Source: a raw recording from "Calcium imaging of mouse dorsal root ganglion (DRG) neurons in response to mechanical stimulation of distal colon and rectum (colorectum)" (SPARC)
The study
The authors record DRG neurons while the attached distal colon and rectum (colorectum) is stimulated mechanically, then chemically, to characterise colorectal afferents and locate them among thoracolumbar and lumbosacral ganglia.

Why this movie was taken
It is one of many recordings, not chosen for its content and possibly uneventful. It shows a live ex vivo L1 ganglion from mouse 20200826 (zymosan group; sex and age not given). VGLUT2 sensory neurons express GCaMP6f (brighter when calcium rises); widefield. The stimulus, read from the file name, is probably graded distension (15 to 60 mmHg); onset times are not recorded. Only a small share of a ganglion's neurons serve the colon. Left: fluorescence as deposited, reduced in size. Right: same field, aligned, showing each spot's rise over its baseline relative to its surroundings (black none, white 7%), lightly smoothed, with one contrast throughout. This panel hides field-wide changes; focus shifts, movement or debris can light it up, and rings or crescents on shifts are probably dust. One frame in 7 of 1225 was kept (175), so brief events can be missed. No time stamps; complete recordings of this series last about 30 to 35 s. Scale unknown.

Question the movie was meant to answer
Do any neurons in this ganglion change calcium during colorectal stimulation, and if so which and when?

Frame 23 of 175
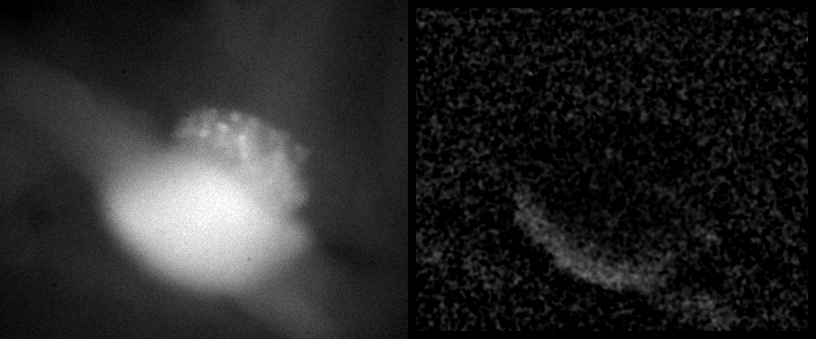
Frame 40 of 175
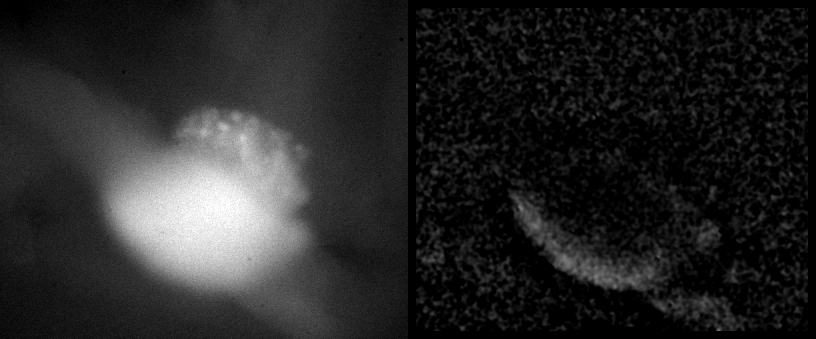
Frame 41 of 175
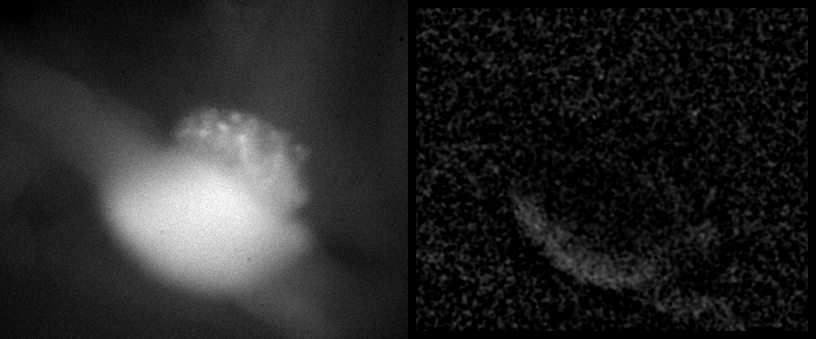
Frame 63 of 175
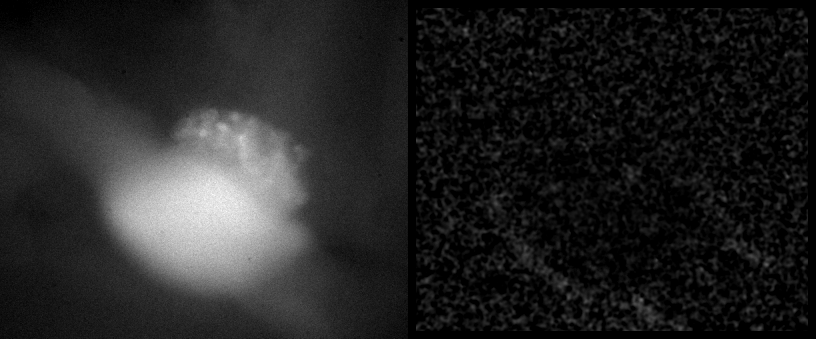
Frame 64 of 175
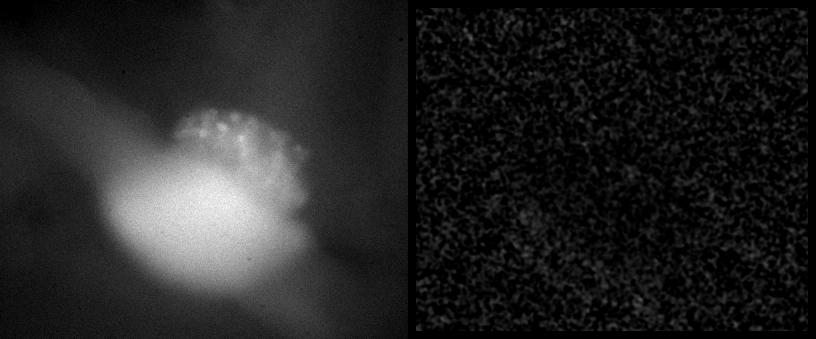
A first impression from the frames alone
The ganglion makes four equal, regularly spaced displacements, as if it were a passive strain gauge for colorectal distension. Seen: flank somata and mass shift together near frames 9, 41, 73 and 106 and return near 32, 65, 98 and 130. Holds last about 23 to 24 frames, and onsets are 32 to 33 frames apart. Sideways shift is similar in the first two steps, then larger. Inference: a programmed stimulus, probably four pressure steps, pulls the ganglion through its nerve or moves it through the bath or mount. The background mentions movement only as an artefact. Here it may supply the missing stimulus timetable, and it warns that in this preparation the stimulus and focus change are locked in time, so rises at stimulus onset could be mistaken for responses.

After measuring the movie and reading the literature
Stretching the gut probably tugs the imaged ganglion
The ganglion shifts sideways and back four times on a regular schedule that fits four gut-inflation steps, further at each step; the source paper already describes and plots such movement as an artefact to be corrected, and the pulling itself was not tested here.

What cannot be tested comes first: there is no pressure log, no unstimulated recording and no slackened nerve, and the background is too blurred to exclude movement of the whole chamber. The cause is therefore inferred.

The ganglion is still tethered to the gut, which is probably being inflated in rising steps. It moves out at frames 9, 41, 73 and 106 and back at 32, 65, 98 and 130. All 8 transitions stand clear of shifted and random timetables, and dust lying over the ganglion stays still, so the camera did not move. The first reader's "equal" is wrong: the shift grows over 4 of 4 steps, 1.37, 1.54, 1.68 and 2.74 pixels. With only four steps, that order alone could be chance 1 time in 24. Return is imperfect, and one later shift, near frames 143-145, lies outside the timetable.

The schedule recurs clearly in 1 of 5 other movies, from the same mouse and level (p 0.004), though direction and drift differ and one of six held-out signs is wrong. In a T12 ganglion of another mouse, four minute growing steps match if recording began about 20 frames differently: six of six held-out signs agree, but a less directed test fails (p 0.12). A third distension movie does not support it and has irregular jumps. Neither of two shear movies matches; one shows a single long step, the other regular rocking.

This fits movement driven by the stimulus program. The paper says that one program runs valves and camera, with 5-second steps of 15, 30, 45 and 60 mmHg. Matching these to the four moves is inference, and whether nerve, surrounding tissue or bath carries the force is unknown. "Strain gauge" goes too far: the shift is not proportional to presumed pressure, its direction varies and it drifts.

The warning about false responses is reasonable but only partly shown. The blurred mass dims by 2.6, 6.0, 12.6 and 15.7%, which is likelier optical than a fall in calcium, though untested. The sharp flank dims by 1-3% and keeps its sharpness in the holds, so a focus change locked to each step is not seen there. None of 29 flank spots rises by more than 2.0% at an onset.

Size reduction and frame selection could not create these long holds, but limit timing and make T12's tiny steps uncertain.

The main point is in print: PMC7991386 reports over 30 micrometres of movement during distension or shear, plots shifts of every frame for a distension protocol, and corrects them. What is left is a possible aid to recovering stimulus times.

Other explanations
1. Stage or whole-chamber motion, about 5-10%. Static dust excludes only camera motion. Evidence for it: background tiles shift in the same general direction. But their fits explain only 0.1-0.4 of variance for most tiles and ganglion glow leaks into them. Growing size and drift argue against a stage motor.
2. Bath or valve disturbance as the route, about 20% as a contribution. The pulsing shear movie shows that a ganglion can rock during flow. Sustained holds favour traction or gut volume, but nothing here separates them.
3. Spontaneous colon rhythm, about 2%: regular to one frame and repeated in a second movie.
4. Calcium change mimicking motion, about 1%: sharp somata shift bodily.
5. The dimming as a calcium fall, about 10%: it is strongest in out-of-focus tissue and also touches nerve and background; tilt, depth change or shading is likelier but was not tested.
6. Processing: the measured left panel is unaligned and only reduced in size, and keeping one frame in 7 cannot make holds of 23-25 kept frames. Sampling does limit timing to about one kept frame and could hide fast movement; reduction and 8-bit depth limit the trust in T12's 0.05-px steps.

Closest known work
Nearest: PMC7991386, opened. Same laboratory, preparation and stimulus; reports, plots and corrects ganglion translation during distension. Left over: this recording as a further example, shift size at each of four steps, and motion used as a clue to stimulus times; the passages read do not give these, though Figure 3C may show the first two for another recording. PMC6513768, opened: same four 5-s steps; says imaging needs movement of no more than a few microns and uses computer-controlled valves. One search for ganglion displacement as a readout of organ distension found nothing relevant.

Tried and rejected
My first draft said that the timetable was absent from both other-mouse distension movies. That test allowed no difference in recording start; with a free offset T12 shows a weak match, so the claim is withdrawn. A tracker with a sign error diverged and was redone. A circular-shift test that included the identity shift was replaced. Tile-wise motion could not separate tissue from chamber. Fixing the offset from step 4 missed by 2-3 frames in the two movies with known times, so T12's offset is uncertain by about that much. Rotation was not measured reliably. Micrometres were not given, because the record's pixel size does not fit. Main and Lyr1 as simultaneous cameras was judged unlikely from unmatched brightness events, but not excluded.

